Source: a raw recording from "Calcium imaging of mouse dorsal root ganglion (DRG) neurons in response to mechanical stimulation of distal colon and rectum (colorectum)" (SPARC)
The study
The authors keep mouse dorsal root ganglia (DRG) connected to the distal colon and rectum (colorectum) ex vivo in 32–34°C Krebs solution, and record sensory neurons during mechanical and then chemical stimulation of the gut, to characterise colorectal afferents and map their positions in thoracolumbar and lumbosacral ganglia.

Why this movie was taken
It is one of many recordings across ganglia, mice and stimuli, not chosen for what it shows. It films the L2 DRG of a male mouse (20200515, 23.8 weeks, saline group). VGLUT2 sensory neurons express GCaMP6f, brighter when calcium rises; widefield. From the file name, the stimulus is probably graded colorectal distension (steps from 15 to 60 mmHg); onset times are not recorded. Only a small share of a ganglion's neurons serve the colon. Top: fluorescence as deposited, reduced in size. Bottom: same field, aligned, showing each spot's rise over baseline relative to its surroundings (black none, white 4%), lightly smoothed; it hides field-wide changes, and movement, focus shifts or debris can light it up. 175 frames, listed as 0 to 34.8 s, keep one in 12 of 2100, so brief events can be missed. Scale is not recorded; the record's pixel size and frame rate do not fit this file.

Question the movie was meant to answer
Do any neurons in this ganglion change their calcium signal during the recording, and if so which, where and when?

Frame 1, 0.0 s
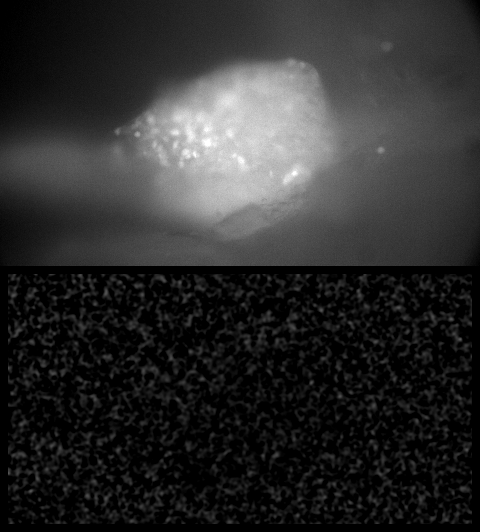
The L2 dorsal root ganglion holds the cell bodies of sensory neurons, each with one axon that splits toward the periphery and the spinal cord. The few that serve the colorectum are known to reach it mainly through the lumbar splanchnic nerves; in mice these afferents mostly have their cell bodies in T10 to L1 (PMC6288476), so L2 may hold rather few. When the gut wall stretches, mechanosensitive channels in their endings depolarise the membrane; spikes travel past the ganglion, and those that invade the cell body open voltage-gated calcium channels. GCaMP6f in the VGLUT2 neurons, most of the sensory population, reports that calcium. Spikes rise and fall in milliseconds, but the calcium signal lasts far longer, so a firing neuron should brighten as a discrete, soma-sized spot. The probable test is which cells respond to graded distension, and at which step.

For now the ganglion looks quiet. Many round cell bodies stand out where it tapers toward a nerve or root, with a smaller bright group on the opposite flank; elsewhere they blur into a haze of out-of-focus neurons. Their standing brightness may reflect strong expression, good focus, or high resting calcium in stressed cells, so it is not evidence of firing. The change map holds only fine noise, slightly weaker over the bright ganglion than off it, with no neuron above baseline.

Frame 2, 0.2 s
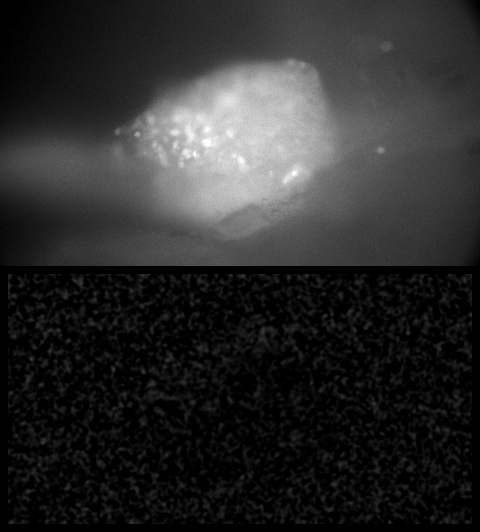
The ganglion stays quiet: no sensory neuron shows a calcium rise over this fifth of a second. The bright cell bodies at the tapered end and the group on the opposite flank keep the same brightness. The change map contains no discrete, soma-sized spot, only very faint smudges over the ganglion that are no stronger than the noise and are probably slight tissue movement or a focus shift.

This fits a resting state in which the gut is not yet distended, or in which none of the few colorectal afferents here has reached threshold. Many visceral afferents are known to fire little or not at all without a stimulus. Silence on the map does not prove silence everywhere. In similar ganglia, single spikes usually raised GCaMP6f in the soma by more than 3% and the signal took one to two seconds to recover (PMC6513768), so a lone spike in a well-focused cell could show here. In blurred or deeper cells, light from neighbouring neurons would dilute the same rise.

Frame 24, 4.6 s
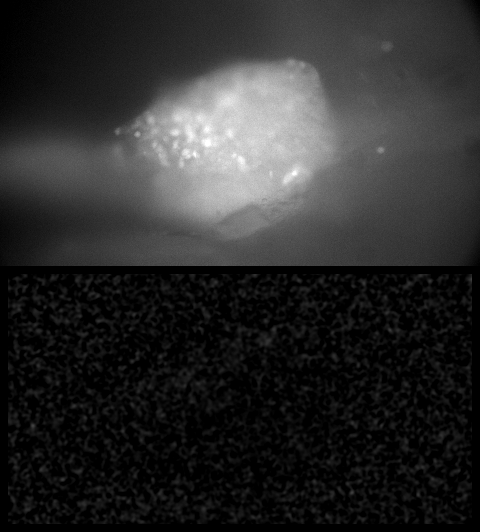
The sensory neurons stay at rest through these four seconds: no cell body rises above its baseline, and the bright groups at the tapered end and on the opposite flank hold steady. A faint haze stays over one flank of the ganglion throughout. It is much wider than one soma and hardly stronger than the flicker between frames, so slight movement or slow focus drift explains it better than firing.

This longer silence says more than the first. A spike in a well-focused soma should have left a calcium signal lasting a second or more, spanning several of these frames. The ganglion also keeps its position and its overall brightness, so nothing yet suggests that the gut or its nerves have been disturbed, and the gut is probably undistended. A neuron firing steadily throughout could still be missed, because its constant calcium would become part of its own baseline.

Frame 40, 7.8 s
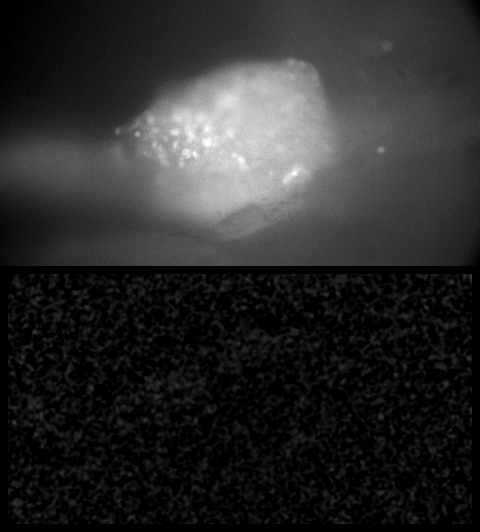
The ganglion is tugged for the first time while its neurons stay silent. At about 7.2 s the whole tissue jumps by roughly 3 to 5% of a soma's width, and by 7.6 s light falls everywhere, by about 1% over the ganglion and 4 to 5% over the surroundings. A change that is largest where there are no focused neurons cannot be a calcium change. A second distension recording of this ganglion shifts in the same way at 7.0 s, so a timed stimulus explains it better than a chance contraction or bath flow. The first pressure step has probably begun, swelling the gut and pulling on the attached nerves or moving the fluid; no pressure record confirms it.

No soma-sized spot rises and decays, and the bright cell bodies stay as they were. The faint haze along the flank away from the smaller group spans many cells without cell-like edges, and strengthens slightly with the shift, which favours movement over a shared calcium rise. If this is the lowest pressure, no visible, well-focused afferent answers its onset. Low-threshold muscular afferents are known to be rare in the splanchnic supply (PMC6288476).

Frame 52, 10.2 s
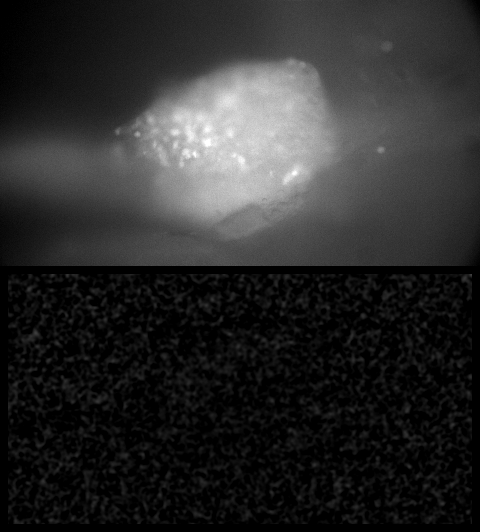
The sensory neurons stay silent while the ganglion remains in its displaced position, creeping slowly back toward where it began. No cell body at the tapered end, in the smaller group or in the blurred remainder brightens as a discrete spot. The broad haze, which also reaches over the sharply focused cells of the tapered end, persists. If calcium had risen in those focused neurons, individual somata should have stood out from the gaps between them. None did, so a displacement of the tissue remains the better explanation.

If the gut is now held at a first, low pressure, the slow creep could be its wall relaxing around the load, though that is a guess. No neuron in view shows the repeated spikes expected of a driven afferent, either at the onset or during the hold. Colorectal neurons could also lie deeper, out of focus, or be absent from this face of the ganglion, so the silence says little about whether L2 serves this gut.

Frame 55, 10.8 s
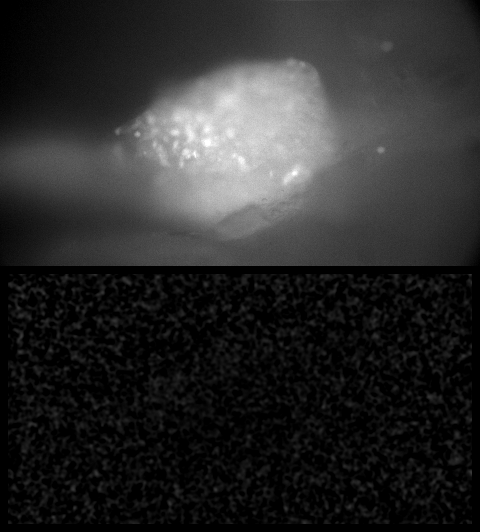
The sensory neurons remain at rest through this further 0.6 s: no cell body at the tapered end or in the smaller group rises as a discrete spot on the change map. The ganglion stays in the displaced position it took at about 7.2 s, with its cells equally sharp, and the faint haze still lies over its upper flank and tapered end.

A maintained distension would hold the nerves pulled in this way. A slowly adapting afferent would go on firing throughout such a hold and keep its soma bright, whereas a rapidly adapting one would fire mainly at the onset. Neither pattern appears in any focused cell. If the gut wall is being stretched, no afferent in view has yet answered with a detectable calcium rise.

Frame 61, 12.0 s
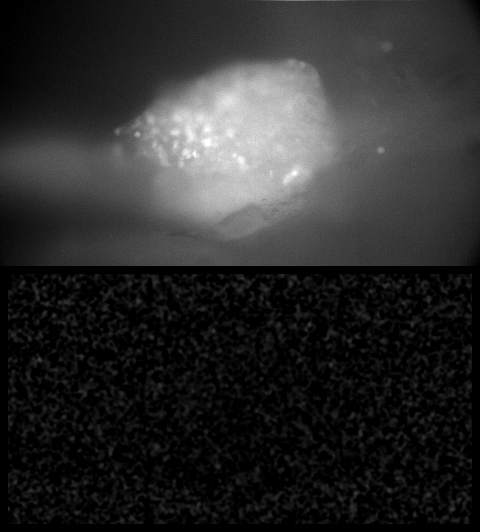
The tug on the ganglion lets go while its neurons stay at rest. Between about 11.4 and 12.0 s the tissue slides back to where it began, and light over the surroundings recovers by some 4%. The displacement has lasted about 4.5 s. A similar preparation used distension steps of 5 s (PMC6513768), so this probably marks the end of the first, lowest step.

No cell body at the tapered end, in the smaller group or in the blurred remainder rises above its baseline, either during the hold or on release. The faint haze over the flank and tapered end drops toward the noise as the ganglion returns. That the two go together supports movement over a shared calcium rise. It also serves as a control: a whole-ganglion shift produces a broad haze but no soma-sized spot, so a discrete spot confined to one cell would be better evidence of spiking.

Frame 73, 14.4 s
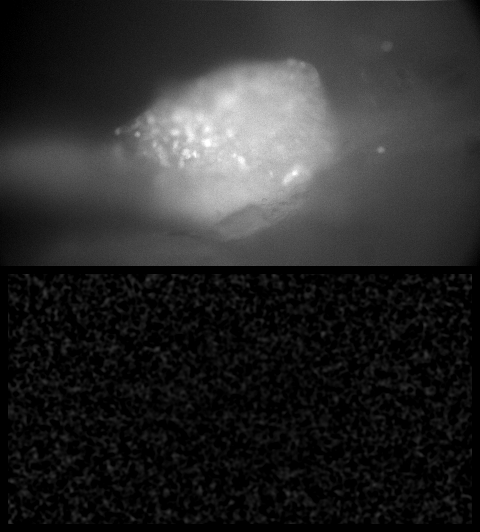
The ganglion rests in its original position for about two seconds and is then pulled again, and still no neuron responds. From about 14.0 s the tissue starts to shift the same way as at 7.2 s and the field dims again, off the ganglion more than on it. This is probably the second pressure step. No cell body at the tapered end, in the smaller group or in the blurred remainder rises above baseline before or during its start.

The noise over the ganglion is low enough that a rise of two percent, decaying over several tenths of a second, should stand out in a focused soma. In similar ganglia a single spike usually raises the signal by more than that (PMC6513768). Firing in the visible, well-focused cells is therefore unlikely here, though activity in blurred or deeper neurons could still be missed.

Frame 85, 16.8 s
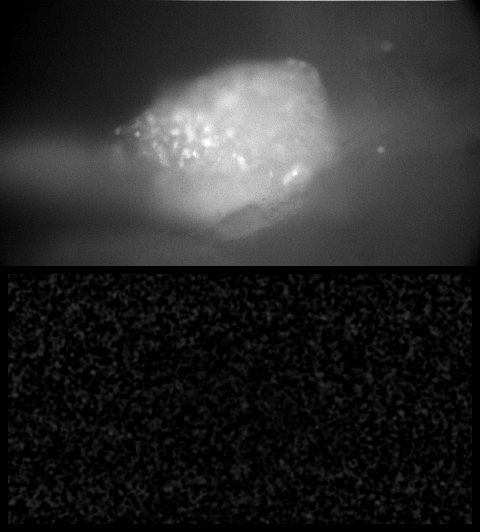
The sensory neurons stay silent while the ganglion settles into its second displacement and is held there. By about 15 s the surroundings have dimmed by roughly 5%, slightly more than in the first episode, and the tissue then keeps still. No cell body at the tapered end, in the smaller group or in the blurred remainder rises above its baseline, and the change map shows only noise that rearranges from frame to frame.

If this is a second, stronger distension, its pressure has not driven any focused afferent in view. Low-threshold colorectal afferents are known to fire at mild stretch, whereas others need stronger stretch or do not respond to it at all. In the splanchnic supply most mechanosensitive afferents are the high-threshold serosal and mesenteric types (PMC6288476), so later steps could still recruit cells.

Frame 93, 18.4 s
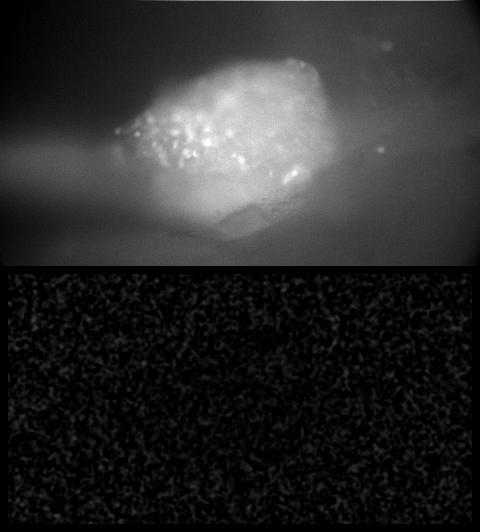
The second pull on the ganglion is released, again without an answer from its neurons. At 18.4 s the surroundings brighten by nearly 5% within one sampled frame while the ganglion gains less than 1%. Light that returns most strongly where there are no focused neurons reports movement of tissue or fluid, not a population-wide calcium rise. The displacement has lasted a little over 4 s, much like the first, which strengthens the reading of timed distension steps.

No cell body at the tapered end, in the smaller group or in the blurred remainder rises above its baseline. The recording is now past its midpoint without a detectable response, and probably two steps have gone by. Firing in blurred or deeper cells remains possible.

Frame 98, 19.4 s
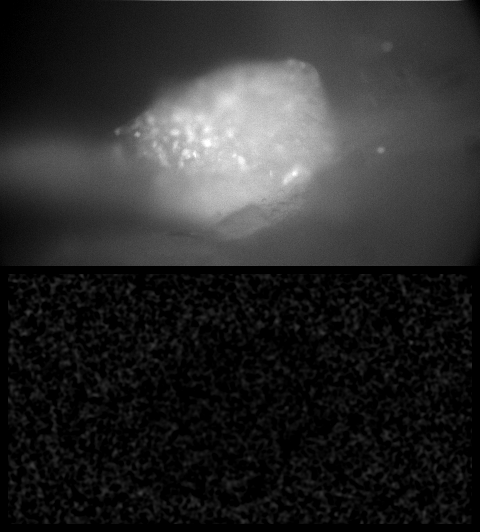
The sensory neurons stay at rest for another second while the ganglion sits back in its undisturbed position, probably the pause between two distension steps. No cell body at the tapered end, in the smaller group or in the blurred remainder rises above its baseline, and the faint flicker rearranges between frames without settling on any soma.

A pause is informative in its own right. A neuron that had fired during the preceding hold should still be dimming over the first second or so, and an afferent sensitive to the gut relaxing or contracting as pressure falls could fire now. Neither is seen, so the visible, well-focused cells appear to have been silent through both the hold and the release.

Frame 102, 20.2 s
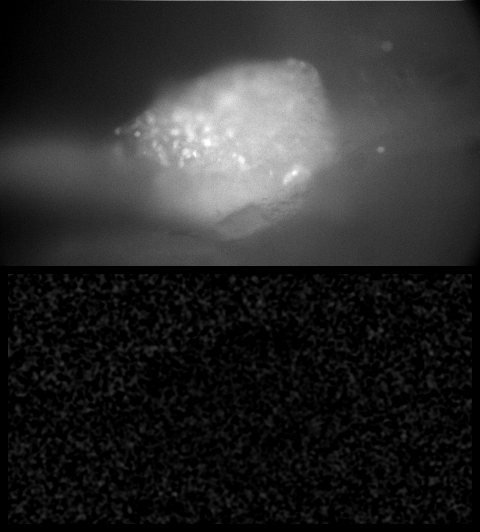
The ganglion is pulled for a third time at about 20.0 s, when the surroundings dim by nearly 4% in one frame and the tissue shifts as before. This is probably the start of the third pressure step, after a pause of about 1.5 s. No cell body at the tapered end, in the smaller group or in the blurred remainder rises above its baseline, and the faint flicker moves between frames without staying on any soma. The shift is only a few percent of a soma's width, too small to hide a strong response.

The map is darkest over the ganglion, especially along its flank opposite the smaller group. Lower noise in bright tissue probably explains most of this. Because the map shows only rises, a slight dimming from bleaching or focus drift would also look black, so the darkness is not evidence that neurons are being inhibited.

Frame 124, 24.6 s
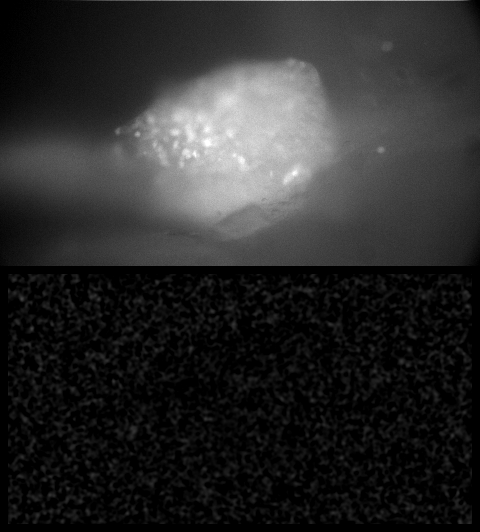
The sensory neurons stay silent through a further 4.4 s, during which the ganglion is held in its third displacement without interruption. If this is a third distension step, of perhaps 45 mmHg in a series from 15 to 60, it should exceed the 20 mmHg usually taken as noxious in mouse colorectum (PMC6513768) and be able to recruit high-threshold afferents. A sustained discharge would have raised a soma and kept it bright. No cell body at the tapered end, in the smaller group or in the blurred remainder does so.

A slightly brighter patch appears just outside the focused cells of the tapered end in the last frame only. It barely exceeds the noise and matches no clear soma, so it counts as a response only if it persists. Colorectal neurons here may be out of focus or absent from this face, or those in view may be insensitive to stretch.

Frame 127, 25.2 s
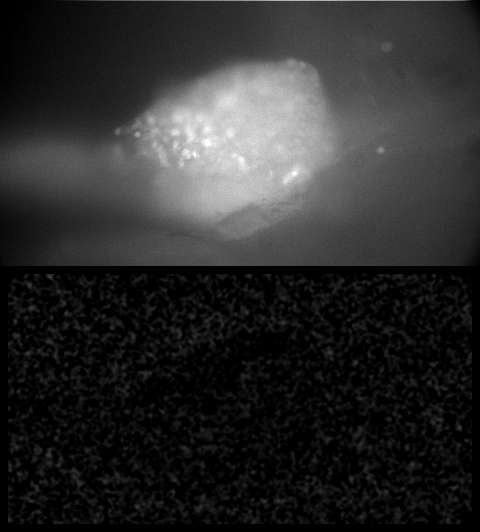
The third pull is released at 25.0 s, and the neurons again stay quiet. The surroundings brighten by about 5% in one frame and the ganglion springs back by roughly half a pixel's worth of tissue, some 5% of a soma's width. The displacement has lasted 5.0 s, as a timed distension step would. With the recoil, the map darkens in a band along the flank opposite the smaller group while the tissue edge just outside it brightens. A sloping margin that moves outward would produce this pair, so it does not mean that neurons there are losing and gaining calcium; no separate somata appear in either.

No cell body at the tapered end, in the smaller group or in the blurred remainder rises above its baseline. The faint patch outside the focused cells at 24.6 s has sunk into the noise by 25.0 s, so it fails the test of persistence.

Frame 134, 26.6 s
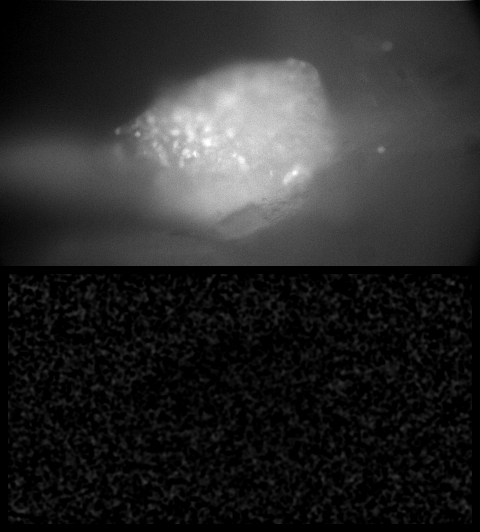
The ganglion stays in its released position until about 26.4 s and is then pulled a fourth time, still without a response from its neurons. The dark band along the flank opposite the smaller group and its brighter outer rim last as long as the release does, and vanish by 26.6 s as the tissue shifts back and the surroundings dim by nearly 6%. The rim therefore follows the position of the margin, not calcium: bleaching would not reverse, and neurons falling silent together would have dimmed as separate somata.

A pause of about 1.5 s followed by another displacement fits the start of a fourth distension step. No cell body at the tapered end, in the smaller group or in the blurred remainder rises above its baseline as a discrete spot at this onset.

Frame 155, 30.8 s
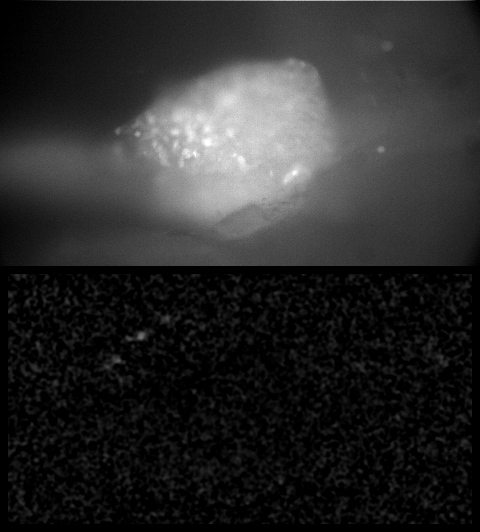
The ganglion is held in its fourth and largest displacement through these 4.2 s, probably the strongest distension step, and at its end one neuron may begin to respond. From about 30.6 s a faint rise of under 1% appears at one place in the focused group, on the flank of its brightest cell. It is small, but it exceeds the slow fluctuations seen there before and the tissue has not moved. A spike or two in a high-threshold afferent would be one explanation; noise or spontaneous firing cannot be excluded. No other visible cell body rises above its baseline during the hold.

The brighter spots on the map lie outside the ganglion. Light appears at 30.0 s near the upper edge of the blurred nerve or root leading from the tapered end and moves steadily alongside the ganglion, two to three soma widths per frame. A calcium response would stay in one fixed soma, and a spike in an axon would cross this distance far faster. One faint particle drifting in the bath explains it, with smoothing across frames leaving its recent positions visible.

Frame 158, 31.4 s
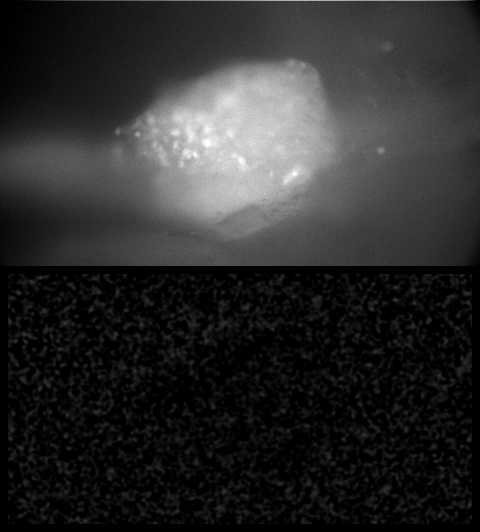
The fourth pull on the ganglion is released at 31.4 s, when the surroundings brighten by over 6% in one frame and the tissue jumps back by about half a pixel's worth, some 6% of a soma's width. The displacement has lasted nearly 5 s, the length of a probable distension step. The faint rise on the flank of the brightest cell in the focused group is still present at 31.0 s, before the jump, at about 1%. Its fixed place and its start before the jump argue against movement, but it is too weak to call a response by itself. No other cell body rises above its baseline.

The particle in the bath passes on along its line beside the ganglion, away from the nerve or root at the tapered end, and has vanished by 31.4 s. Its light moves from place to place, so it reports flow in the bath and not firing.

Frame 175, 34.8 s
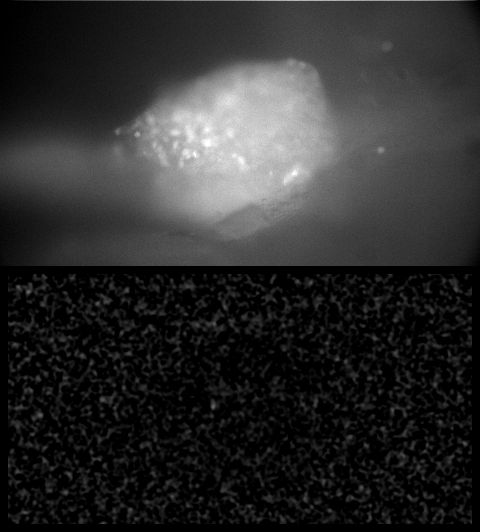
One sensory neuron in the focused group at the tapered end has probably fired. Its signal is faintly above baseline from 31.4 to 32.8 s, steps up to just over 2% by 33.0 s, stays there until 34.4 s and falls to about 1% by 34.8 s. A rise within a sampled frame, a plateau of over a second and a partial decay fit GCaMP6f reporting a few spikes close together. In similar ganglia one spike usually raises the signal by more than 3% (PMC6513768), so overlapping light may dilute this one, or the cell may respond weakly.

The rise covers a spot about half as wide as a bright soma, on one flank of the brightest cell. The far flank of that cell does not change, so a smaller or partly hidden neuron pressed against it is likelier than the bright cell itself, whose core is clipped in the image. Movement is a poor explanation: the ganglion has held still since 31.4 s, earlier and equally large shifts left this place unchanged, and no paired dimming appears.

The main rise comes about 1.6 s after the release of the probable fourth step, when a stretch-driven afferent should be falling silent. A delayed discharge, a response to the gut contracting after release, and spontaneous firing are all possible.

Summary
Sensory neurons in the L2 ganglion send axons to peripheral targets, for a few of them the colorectum. Stretch of the gut wall opens mechanosensitive channels in their endings; spikes that invade the cell body admit calcium, which GCaMP6f in the VGLUT2 neurons reports as a slow, soma-sized brightening. The ganglion was displaced four times, at about 7.2–11.8, 14.0–18.4, 20.0–25.0 and 26.5–31.4 s, by a few percent of a soma's width, with a dimming of the whole field that was strongest off the ganglion and largest in the last episode. These are probably the four distension steps pulling on nerves or moving fluid: each lasts 4 to 5 s, and a second distension recording of this ganglion shows the same pattern at nearly the same times. No visible neuron responded to the first three. A broad haze over one flank (to about 12 s) and a rim there at 25.0–26.4 s followed tissue position. A particle drifted through the bath at 30.0–31.2 s. One neuron against the brightest cell of the tapered end rose faintly from about 30.6 s, stepped up to just over 2% at 33.0–34.4 s and had fallen to about 1% at 34.8 s. It probably fired a few spikes, though one small event is not proof.

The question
The movie answers it largely for focused cells. One neuron at the tapered end, probably a small or partly hidden cell on the flank of the brightest one, raised its calcium: faintly from about 30.6 s, clearly from 33.0 s, with partial decay by 34.8 s. Movement does not explain it, since earlier shifts of the ganglion left that place unchanged. Its faint start falls at the end of the fourth probable step and its main rise about 1.6 s after release, so it does not look like a simple response to stretch. No other focused neuron showed a brief rise of about 2% or more. Slow changes, steady firing, blurred or deeper cells and weaker signals could be missed. Step times are inferred from movement, not from a pressure record.

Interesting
1. The focused neurons stay silent through what are probably the first three distension steps, two or more of them at pressures taken as noxious. L2 may hold few colorectal neurons, since splanchnic afferents lie mostly in T10 to L1 (PMC6288476), or those in view may serve other organs. I am moderately confident of the silence, less so of the steps. Recording pressure alongside, and back-labelling colorectal neurons, would test it.

2. The one neuron rises mainly after the probable release. This could be an after-discharge, a response to the gut contracting once pressure falls, or spontaneous firing. Confidence is low with a single event. Repeated steps with a longer recording afterwards, and then with gut smooth muscle blocked, would separate these.

3. The ganglion moves with each probable step, most in the last. The tug might itself stimulate axons or cell bodies. The repeated movement is clear; its origin is a guess, since fluid displaced by the swelling gut could do the same. Filming the gut alongside, or clamping the nerve near the ganglion, would test this.

